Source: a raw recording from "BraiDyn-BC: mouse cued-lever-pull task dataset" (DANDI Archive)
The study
25 mice were imaged over 15 sessions while learning to pull a lever for water, with rest and sensory-stimulation recordings too. The collection was made to relate cortex-wide activity to movement and behavioural change during learning.

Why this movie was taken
It is one of many routine recordings, not chosen for its content. A water-restricted, head-fixed, awake male mouse (VGluT1-Cre::Ai162, 112 days old) is on training day 9. Excitatory neurons express GCaMP6s; wide-field imaging through intact skull shows population calcium activity, not single cells. Olfactory bulbs are at top, visual cortex at bottom, left hemisphere on the left. Left panel: blue-excited fluorescence, fixed contrast. Right panel: blue minus violet dF/F (brighter = more active; -4.2% to +20.1%), relative to each pixel's 25th percentile in this clip; some vessel signal may remain. 199 frames, 0-59.4 s, about 0.3 s each (9 raw frames averaged), so faster changes are blurred. No spatial scale. Tones (0.2 s) at 3.9 and 57.1 s, both followed by successful pulls; water at 4.1 and 57.4 s. Pulling and licking bouts also recur between tones, e.g. pulls at 8.7-10.1, 16.3-21.0, 32.7-34.8 and 50.2-51.4 s.

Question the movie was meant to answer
Does activity across the dorsal cortex change around tones, pulls, licks, water and other movement, and if so where and when?

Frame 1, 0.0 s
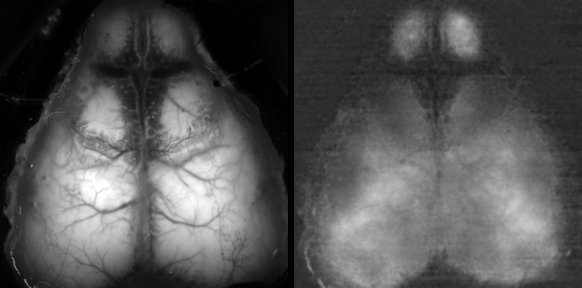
The dorsal cortex of an awake, thirsty mouse is seen here through the skull as two linked sheets of excitatory neurons. Frontal motor areas lie behind the olfactory bulbs, somatosensory cortex lies further back and to the sides, and retrosplenial and visual cortex lie at the rear. When these neurons fire, calcium enters and GCaMP6s brightens. Each spot pools many cell bodies, dendrites and axons, probably weighted toward the upper layers, and the slow indicator outlasts the spiking. Blood absorbs light, so vessels and the midline sinus stay dark in the raw fluorescence.

In a trained mouse, a tone should engage auditory and motor circuits, the pull forelimb motor and somatosensory cortex, and licking orofacial areas. The recording tests where and when such activity appears.

Nearly four seconds before the first tone, the cortex is already active but unevenly so. Both hemispheres carry a raised band running from parietal-somatosensory cortex toward the posterolateral margin, while frontal motor cortex is closer to its low baseline. The rough bilateral symmetry fits callosal coupling or shared thalamic and arousal drive. Both bulbs are also strongly active, the right more so, probably through sniff-driven mitral and tufted cells. One frame cannot separate spontaneous activity from the aftermath of an earlier movement.

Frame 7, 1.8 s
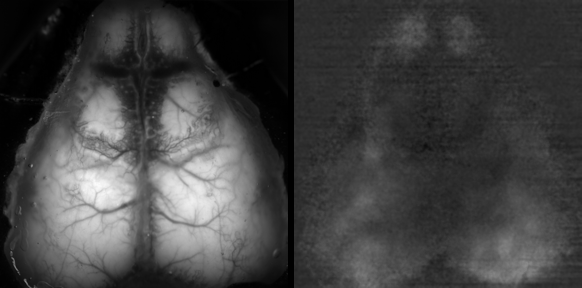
The dorsal cortex is coming out of a widespread bout of excitation and settling toward baseline, about two seconds before the tone. A lever pull is logged at 0.3 s; around it posterior visual cortex climbs further, from about 8 to 13%, and the midline rises slightly, while frontal motor cortex barely changes. Activity then falls in both hemispheres. Frontal motor and midline retrosplenial areas quieten earliest. Posterolateral visual cortex holds out longest, especially on the right, where a patch remains at 1.8 s, and a small lateral spot near the left frontal-somatosensory border also outlasts its surroundings.

A decline over about 1.5 s fits GCaMP6s calcium clearing after firing drops, so spiking probably fell sooner and more sharply than the signal. The shared timing suggests the end of a movement or waning arousal; faint skull-edge outlines at 0.6-0.9 s hint at very slight motion, and vessel traces then make fine local detail less trustworthy. Both bulbs dim too, mostly by 1.2 s, perhaps as sniffing slows. The initial activity was therefore a transient, not a steady state. It was already high before the logged pull, so its trigger remains unknown.

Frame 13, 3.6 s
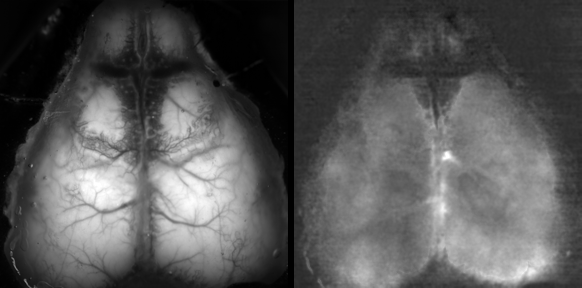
The cortex reaches its quietest state by about 2.1-3.0 s, then abruptly enters a cortex-wide change by 3.3 s, before the 3.9 s tone and as licking begins at 3.4 s. Visual cortex keeps weak bilateral activity during the lull, and faint paired frontal patches emerge by 2.7-3.0 s. The bulbs fall near or below baseline by 2.4 s and recover only slightly, so this is not a return of the opening pattern.

The new signal is brightest along the midline sinus and a right-sided vein joining it, so blood contributes heavily. Uncorrected fluorescence over the sinus jumps by about 20% in one frame; that fits veins losing absorbing blood, not filling. In other mice, dural vessels constrict and large draining veins lose haemoglobin at locomotion onset (PMC4181491, PMC11931294), so bodily effort at the start of licking is a plausible cause, and slight brain motion could add to it. Yet the right hemisphere and frontal cortex brighten further by 3.6 s while the finer venous branches fade, which fits excitatory activity rising too, probably with movement or arousal. The tone cannot have triggered this onset.

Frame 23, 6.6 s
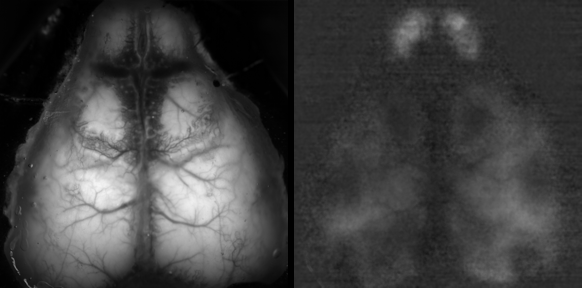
The cortex moves from a diffuse pre-tone rise, begun with licking, into a structured response spanning the tone, rewarded pull and water, then a sequential decline. By 4.2-4.5 s, frontal motor cortex, lateral somatosensory spots and paired medial parietal-somatosensory patches are active, all stronger on the left; the left frontal strip reaches about 14% and the left patch about 16%. This fits limb and orofacial drive, with the left bias perhaps reflecting the right forelimb that works the lever. Tone, pull and water fall too close together to separate, and the earlier rise continues underneath. The midline venous signal fades as these areas brighten, favouring firing over blood.

Frontal activity drops first. The parietal patches stay strong at 5.1 s, then give way, as licking and pulling stop at 5.6-5.8 s, to oblique bands toward the posterolateral margin that are faint by 6.6 s. This order suggests later sensory or postural processing, though GCaMP6s clearance contributes.

Both bulbs fall below baseline at 4.2-4.5 s and are strongly active from 5.7 s, perhaps as licking alters sniffing, although blood may deepen the dip. Bands plus active bulbs recall the opening frame, suggesting that was also the aftermath of movement.

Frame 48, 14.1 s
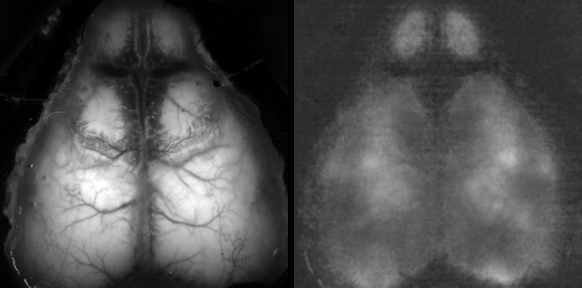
The cortex now runs through two more bouts without a tone or water, each carrying its own pull and licking. It is quiet at 7.8 s, but by 9.0 s, during the 8.7-10.1 s pull, both hemispheres are active and the paired medial parietal-somatosensory patches are strongest. This ties those patches to movement, probably limb or trunk feedback and posture, rather than to tone or reward. At 10.2 s they remain bright, the right more so. By 11.7 s most cortex is very dim, with only a faint right patch and left posterior visual activity remaining; less firing and delayed blood inflow could both contribute.

A second pull with licking runs from 12.7 to 13.9 s. At 12.9 s the midline sinus and its tributaries dominate, so this is largely vascular, but the parietal patches are already rising. By 13.2 s they reach about 11%, and by 14.1 s, with the veins faded, lateral somatosensory foci and posterior visual cortex join them. As at 3.3 s, the venous signal marks bout onset.

The bulbs dip at 9.0 s but stay bright at 12.9 s, so venous change alone does not explain their dips.

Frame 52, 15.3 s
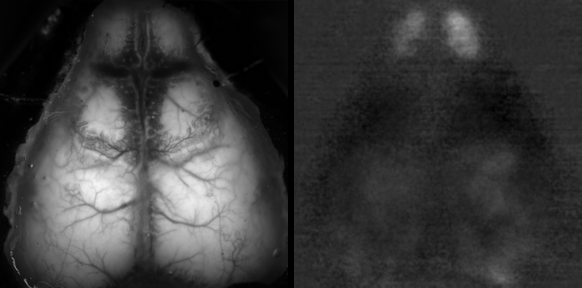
The cortex ends this bout front to back, with one last regional surge. At 14.4 s right somatosensory-parietal cortex brightens further while frontal motor cortex is already fading. The left counterpart is weaker, so shared arousal or callosal coupling alone does not explain the pattern; left-sided body or whisker input could add to it, but that is a guess.

Nearly everything then falls within about 0.9 s. By 15.3 s, frontal and anterolateral cortex lie below baseline, while the right parietal patch and right posterior visual cortex linger faintly. These were the strongest sites, so part of their persistence is simply calcium clearing from a higher peak. The frontal undershoot could mean reduced firing, incompletely corrected blood inflow after the bout, or both. It comes a second before the next pull, so no sustained frontal preparation is visible yet.

The bulbs decouple from cortex: the right stays bright as the left dims, perhaps through unequal nasal airflow.

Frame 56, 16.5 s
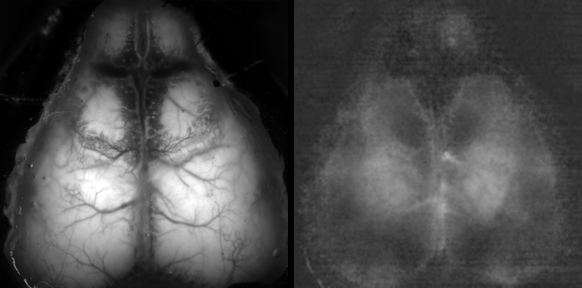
The cortex switches from a deep lull into a new bout as licking and the 16.3 s pull begin together. Through 15.9 s both hemispheres stay at or below baseline, frontal motor cortex included, so no slow preparatory build-up is visible. The switch occurs within about one frame, too coarse to order firing against lever or tongue movement.

Veins dominate first: at 16.2 s the midline sinus and its tributaries are brightest. At 16.5 s the sinus holds at about 11% while the paired parietal-somatosensory patches double to 9-10% and anterolateral frontal cortex brightens, so tissue is catching up with the veins. This repeats the 3.3-3.6 s sequence, probably an effort- or posture-linked venous effect beneath rising excitation. The patches' return with a pull strengthens their link to movement, probably through limb and body feedback. Paired medial frontal areas lag behind, so motor cortex is not recruited uniformly, although uncorrected blood could mask some of their signal.

The right bulb, still bright at 16.2 s, dims sharply by 16.5 s, again near a pull; a brief change in sniffing is one possibility.

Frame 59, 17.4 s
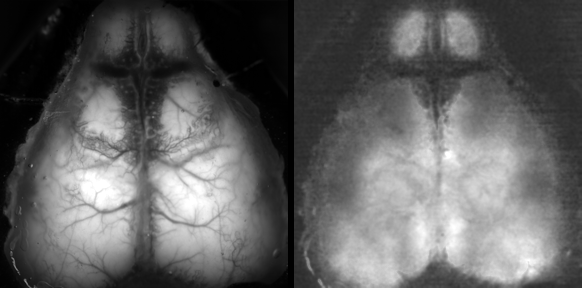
The cortex escalates from local movement-related excitation to a near-global state about 0.8 s into the pull. At 16.8 s the venous pattern has gone, leaving compact paired parietal-somatosensory patches, probably driven by limb and body feedback, while medial frontal, retrosplenial and most visual cortex remain low. By 17.1 s both retrosplenial strips, posterior visual cortex and both bulbs switch on almost together. By 17.4 s visual cortex, especially the right, and medial cortex further forward climb higher, while anterolateral frontal cortex lags or slips back.

The sinus is now a dark line between bright retrosplenial strips, and the rise takes about one frame, so firing explains it better than slow blood inflow. A bright spot by the right midline vein remains suspect.

A surge in arousal or whole-body movement, with renewed sniffing, could recruit these areas together; in other mice, running and arousal engage retrosplenial and visual cortex. Its delay, and the parietal dominance of the 8.7 s pull, argue against a fixed pull command.

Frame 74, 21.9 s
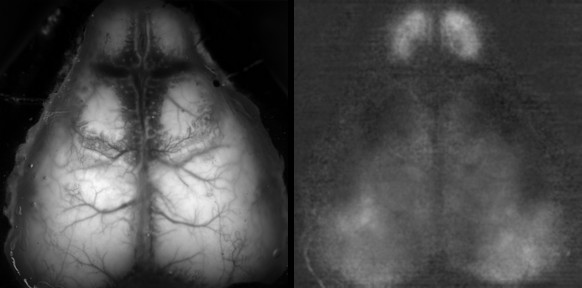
The cortex holds a high, fluctuating state through the rest of the pulling bout, then collapses soon after its end at 21.0 s, losing about two thirds of its signal within 0.9 s. The global surge becomes more focal by 18.0 s: the paired parietal-somatosensory patches peak as the posterior retrosplenial strips fade. At 18.9 s the left patch is strongest, with a smaller focus in front and to its side. By 21.0 s the right patch is broader. This shifting balance suggests changing limb and trunk feedback, perhaps from alternating posture or stepping, over a shared arousal drive.

The sinus flares at 17.7-18.3 and again at 20.4 s, without matching patch peaks the second time, so venous pulses are not confined to bout onset. Both flares accompany renewed licking, at 18.0-18.6 and 20.4-20.6 s, which suggests each fresh burst of effort squeezes blood from the veins.

At 21.9 s frontal cortex is back at baseline, while posterolateral areas linger, again the post-movement pattern. The bulbs, brightest at 20.4 s, remain active, so sniffing-related drive probably outlasts the pull.

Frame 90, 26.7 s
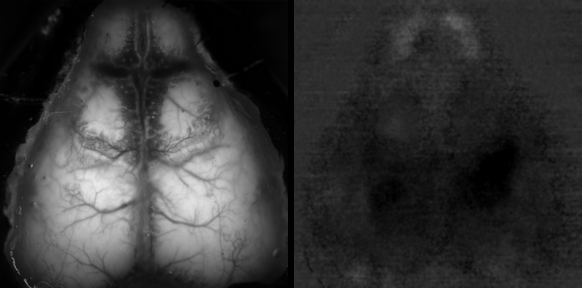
The cortex falls into a deep trough and then produces another short bout, with licking from 24.3 s and a pull at 24.4-25.3 s but no tone or water. By 22.8 s even the posterolateral remnant is almost gone, and the lowest signal lies in paired oblique somatosensory-parietal bands. Reduced firing, or incompletely corrected blood inflow after the long bout, could produce this.

At 24.3 s, as licking starts, the midline sinus and its tributaries flare again while the parietal patches stay relatively dark. They start from the deepest trough, however, and rise as fast as other areas. By 24.9-25.2 s the veins have faded and excitation spreads through parietal, anterolateral frontal, lateral somatosensory and posterior visual cortex, sparing medial frontal areas. The left parietal patch is now among the strongest sites, so this pull too recruits probable limb and body cortex, within a broader orofacial and arousal response. The bulbs, declining since the long pull, reach their low at 24.6 s and recover by 25.8 s, perhaps with altered sniffing.

By 26.7 s most cortex is below baseline except faint left frontal and posterior visual spots. The right parietal trough is broadest although the left patch had been brighter, so the undershoot does not simply mirror preceding activity.

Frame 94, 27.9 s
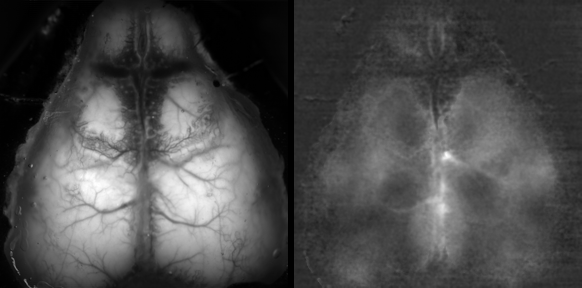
The cortex starts a new bout from lateral somatosensory areas, then widens it across most of both hemispheres as licking begins at 27.7 s, with no tone or water. While the parietal troughs deepen, a lateral patch appears at 27.0 s and strengthens by 27.3 s, the right side leading and a weaker left partner following. It lies where whisker barrel cortex is expected, about 1.5 mm behind bregma and 3 mm or more to the side (PMC5798595), judged from the cortex's proportions. Its compact form, and its start about half a second before tongue contact, fit local firing, perhaps as the whiskers or face begin to move.

Only by 27.6 s, with the first licks, do the sinus and tributaries flare, so vascular change does not always come first. Faint skull-edge outlines suggest slight movement contributes. By 27.9 s the veins remain bright, but anterolateral frontal, lateral somatosensory, retrosplenial and left posterior visual cortex also rise, consistent with orofacial drive and arousal over a shared vascular or motion signal. The parietal patches and medial frontal areas remain relative gaps, and no pull has yet been made. The bulbs dim before the flare, perhaps as sniffing changes, so blood at the flare cannot fully explain their dip.

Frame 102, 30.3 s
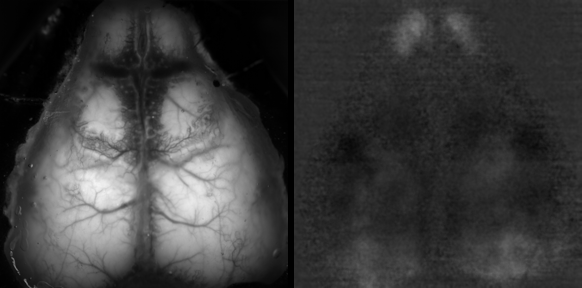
The cortex turns its licking-related rise into a focal somatosensory response around a brief pull at 28.4-28.6 s, then shuts down from front to back. As the venous flare fades between 28.2 and 28.8 s, excitation fills the parietal gaps and concentrates in paired somatosensory foci, medial to the lateral patches that began the bout. The foci peak at about 14% at 28.8-29.1 s, just after the pull, and their position in front of and lateral to the parietal patches fits forelimb somatosensory cortex. Strengthening as the veins dim favours firing, probably from limb feedback. Medial frontal areas stay relative gaps throughout, so the bout recruits motor cortex only partly.

Frontal cortex drops sharply by 29.4 s, while the right focus outlasts the left. By 30.0 s both are faint remnants, and posterior visual cortex again lingers longest. At 30.3 s the deepest troughs lie in lateral somatosensory cortex, near the early-active patches; reduced firing or incompletely corrected local blood inflow could explain this.

Both bulbs recover from 28.8 s, the left first, and stay bright as cortex falls quiet, so sniff-related drive probably outlasts the bout.

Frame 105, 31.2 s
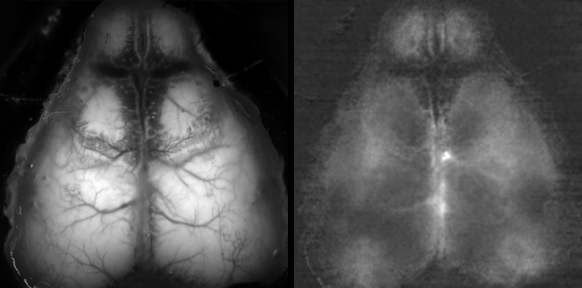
The cortex leaves its lull for another broad bout as the mouse licks and pulls at 30.9-31.5 s, with no tone or water to trigger it. At 30.6 s the lateral somatosensory troughs partly fill and the midline rises faintly, while medial frontal and parietal areas stay low, so there is at most a weak rise just before movement. By 30.9 s the sinus and its tributaries flare with the first tongue contact and lever movement, and faint skull-edge outlines appear, so blood and slight motion contribute.

At 31.2 s the sinus is still near its peak while anterolateral frontal, lateral somatosensory and posterior visual areas brighten markedly on both sides. Their growth is steeper than the veins' and favours added excitation, probably from orofacial and limb movement with arousal. The medial frontal and parietal areas again remain relative gaps, as at 27.9 s, even though a pull is under way; a parietal-led pattern is therefore not an obligatory accompaniment of pull onset.

The bulbs do not dip this time: their focal signal becomes diffuse, perhaps as shared blood or motion signal masks patterned sniff-related drive. A bulb dip is therefore not a fixed companion of bout onset.

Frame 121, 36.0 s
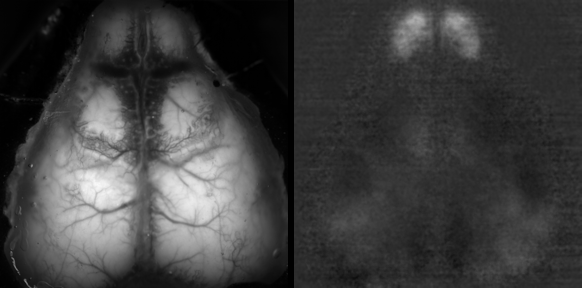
The cortex is already coming down from the preceding pull when the 32.7 s pull begins, and it re-excites only once the new pull is under way. By 32.1 s the venous signal has gone, leaving a right somatosensory focus and bilateral posterior visual activity, but both weaken by 32.7 s. That gives no sign of a cortex-wide preparatory ramp, though a small motor command could be lost in the averaging.

By 33.6 s somatosensory-parietal cortex is strongly active, more so on the right, along with right visual cortex, while anterior frontal cortex stays low. This order suggests limb and body feedback plus arousal, for the mouse is pulling without licking. Licking starts at 33.9 s, and in that frame the sinus flares hard; frontal areas join by 34.2-34.5 s as the flare falls. Their late rise fits tongue and jaw motor drive, though some may be vascular or motion. Far-lateral gaps over probable whisker barrel cortex persist, so recruitment is not global.

Activity fades soon after the pull ends at 34.8 s. By 36.0 s most cortex is near or below baseline, with faint posterolateral and paired medial frontal-parietal remnants, so the medial areas do not always quieten first. The bulbs, brightest at 33.9 s, stay active, probably through continued sniffing; pulling does not necessarily dim them.

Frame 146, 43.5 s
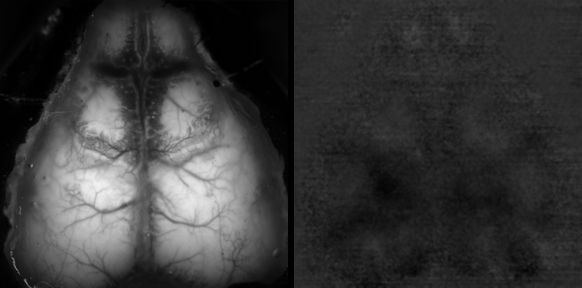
The cortex runs through two more bouts without a tone or water, each with a pull and licking. The first, at 36.9-37.5 s, combines flaring veins with broader excitation of anterolateral frontal and lateral cortex. By 38.4 s it has shrunk to a mainly left parietal-somatosensory patch and a right posterior visual spot.

At 39.6 s paired lateral somatosensory patches, the right stronger, stand out while posterior parietal and visual cortex lies below baseline. Visual cortex is therefore not always last to quieten. As at 27.0 s, patches over probable whisker cortex precede movement onset, perhaps through whisker or facial input. The pull at 40.0 s and licks at 40.2 s bring a venous flare, and by 41.1 s, with the veins faded, frontal, somatosensory and parietal areas are active on both sides, strongest in right somatosensory cortex, which favours firing. Left lateral and frontal-somatosensory foci outlast the bout at 42.3 s. A weak rise with no logged pull or lick then crosses midline and right lateral visual cortex at 42.6-42.9 s. Only a left parietal trough stands out by 43.5 s.

Both bulbs sink far below baseline from 39.0 to 40.8 s, beginning before the flare, perhaps as sniffing slows, and recover to about 5% at 42.6 s. Bulb activity therefore does not reliably outlast a bout.

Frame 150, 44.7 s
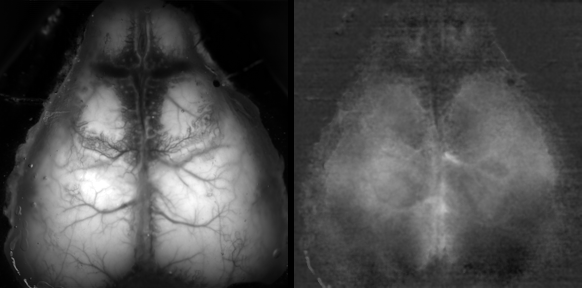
The cortex starts another bout laterally and then recruits the posterior midline, just ahead of a pull at 44.6 s and licks from 44.5 s, with no tone or water. At 43.8-44.1 s paired lateral somatosensory patches and weaker frontal patches emerge while posterior visual cortex sinks far below baseline. This repeats the 39.6 s pattern, so visual suppression with activation of probable whisker cortex may be a recurring state before movement, perhaps as the whiskers or face move and visual firing falls; residual blood effects could deepen the dip.

By 44.4 s, the frame that includes the first lick, retrosplenial cortex brightens on both sides as a broad wedge, with little vein detail, favouring firing, although the sinus is beginning to brighten too. At 44.7 s the sinus and right tributary flare, with skull-edge outlines suggesting slight motion, as frontal, somatosensory and parietal cortex rise together. Visual cortex lags, especially on the right, so retrosplenial recruitment can separate from the visual activation it accompanied at 17.1 s.

Both bulbs dip at 44.1-44.4 s, before the full flare, and recover by 44.7 s, perhaps as sniffing changes at movement onset.

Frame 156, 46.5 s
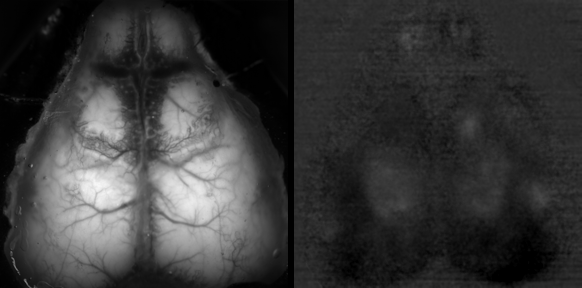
The cortex turns the broad rise into a parietal-somatosensory response after the brief 44.6 s pull, then shuts down within about a second, with no tone or water. By 45.0 s the veins have faded and a left patch strengthens; by 45.3 s its right partner is distinct too. Growth without vein detail favours firing, probably from limb or body feedback. Along the posterior midline the venous signal collapses in one frame, while the retrosplenial cortex beside it declines gradually, from about 7 to 5% on the left by 45.3 s. That slower course fits GCaMP6s clearance, so the wedge probably combined firing with a venous signal.

Paired posterolateral spots outlast nearby lateral cortex from 45.6 s, perhaps in auditory or lateral visual areas. By 46.5 s the parietal patches, a right lateral spot and a small right frontal focus, distinct since 46.2 s, remain over visual cortex far below baseline, deepest on the right. Shutdown is therefore not always front to back.

Both bulbs surge at 45.3-45.6 s and drop abruptly by 45.9 s, perhaps a brief sniffing bout, although motion or blood could sharpen that fall.

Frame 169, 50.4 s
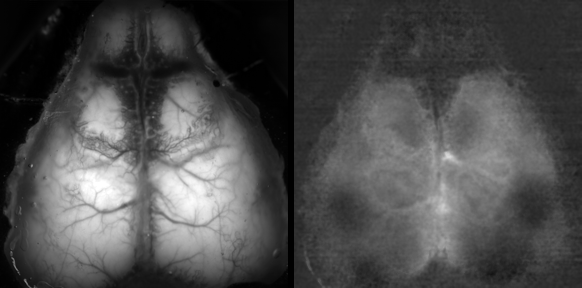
The cortex completes a bout around the 47.0-47.4 s pull and licks, without a tone or water, falls silent, and enters another as the 50.2 s pull begins. At 47.1 s the sinus and tributaries flare while frontal and somatosensory cortex rise over still-suppressed visual cortex. By 47.7 s the veins have faded but paired somatosensory-parietal areas are stronger, again favouring firing, perhaps from body feedback. Nearly all cortex is quiet by 48.6 s, and oblique lateral troughs deepen by 49.2 s to the lowest cortical average so far, from reduced firing, residual blood inflow or both.

At 49.8 s, just before the pull and licks, paired posterior retrosplenial strips brighten beside a darker sinus, without a venous flare. This supports firing in the 44.4 s wedge, which also came at the edge of a pull. Arousal or posture just before movement could drive it; two cases cannot show a pull command. By 50.1 s the veins flare and frontal and anterolateral cortex rise, with the parietal patches, which start from a deeper trough, still relative gaps and filling by 50.4 s.

Both bulbs are bright at 47.7-48.6 s and below baseline by 49.8 s, before the flare, perhaps as sniffing changes.

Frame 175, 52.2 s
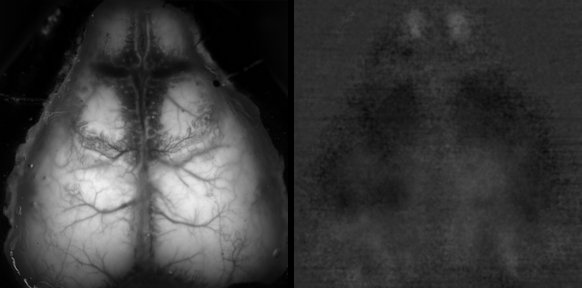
The cortex carries the pull's excitation from a frontal-lateral onset into somatosensory-parietal and then posterior areas, and shuts down within about a second of the pull's end at 51.4 s. At 50.7 s, just after the 50.2-50.6 s licks, the vein signal peaks, but by 51.0 s it has halved while lateral somatosensory-parietal cortex stays bright on both sides. The parietal areas filling after pull onset supports limb and body feedback.

As frontal cortex fades at 51.3-51.6 s, posterolateral visual cortex brightens on both sides. Slow GCaMP6s clearance cannot produce a rise, so part of this front-to-back order is probably late recruitment. Paired far-lateral gaps persist until 51.9 s. They lie about where whisker barrel cortex is expected (PMC5798595), and where lateral patches preceded earlier bouts, with auditory cortex probably further back; whisker cortex may therefore stay relatively quiet during this pull, though residual blood effects are possible.

The right parietal patch fades last; by 52.2 s frontal cortex and a left parietal trough lie below baseline. Both bulbs, dim at 50.7 s, rebound by 51.3-51.6 s, probably with renewed sniffing.

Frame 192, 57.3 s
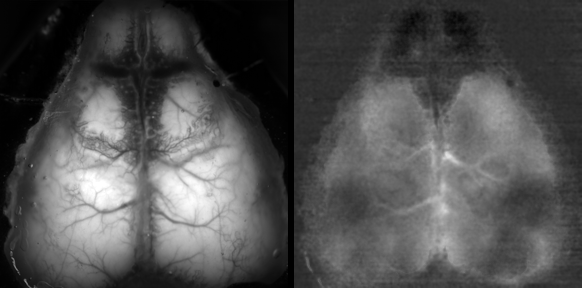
The cortex spends most of this interval in a deep, patterned quiet, then is strongly recruited around the second tone. Paired parietal-somatosensory troughs and a right visual trough are present by 53.1 s, fill during a weak, broad rise at 53.4-53.7 s that accompanies a brief pull at 53.3 s, then return. By 56.4 s they are deeper and visual suppression is bilateral, while anterolateral frontal cortex is slightly raised. Deepening without a strong preceding bout favours reduced firing over leftover blood inflow, and the load sensor shows little body movement. Both bulbs stay far below baseline from 54.6 s, probably reflecting altered sniffing.

Medial frontal and retrosplenial strips rise by 56.7 s, before the 57.1 s tone, as at 49.8 s, so part of the new bout precedes the cue. By 57.3 s the sinus and tributaries flare as both hemispheres brighten, strongest anterolaterally. Tone, first licks, pull and water fall within two frames, and similar flares came with licks and pulls without tones, so movement explains it at least as well. Far-lateral gaps lie over probable whisker cortex; the posterolateral edge, nearer auditory cortex, rises with everything else and shows no distinct tone response. The parietal patches do not yet lead, and the bulbs remain below baseline.

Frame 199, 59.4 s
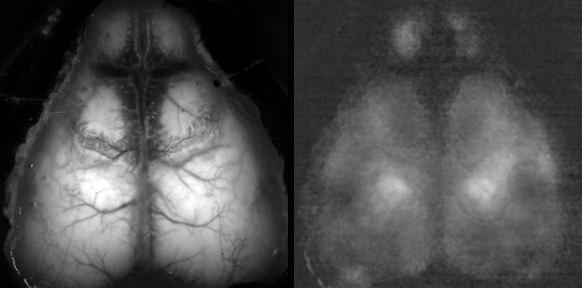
The cortex turns its frontal-lateral onset into a parietal-led response during the rewarded pull, as it did after the first tone. Anterolateral frontal cortex, near tongue and jaw motor areas, strengthens on both sides around medial frontal gaps while the mouse licks, and the left parietal-somatosensory patch emerges by 57.6 s with its right partner lagging, matching it only by 59.1 s. The left patch grows as the veins fade at 57.9 s, favouring firing. Its lead could reflect right-forelimb or right-sided body feedback, and the right's later rise added postural or licking input, but both are guesses.

Frontal cortex dims by 58.8 s while the patches persist to 59.4 s, two seconds after water but only about half a second after pulling and licking end at 58.9-59.0 s. They also follow unrewarded pulls, so movement explains them better than reward. The far-lateral gaps over probable whisker cortex and the right visual trough are lowest at 57.9-58.2 s, then partly fill; neither shows a response tied to the tone.

The bulbs stay below baseline through 57.9 s and rebound by 58.8 s, the left more strongly, probably with renewed sniffing.

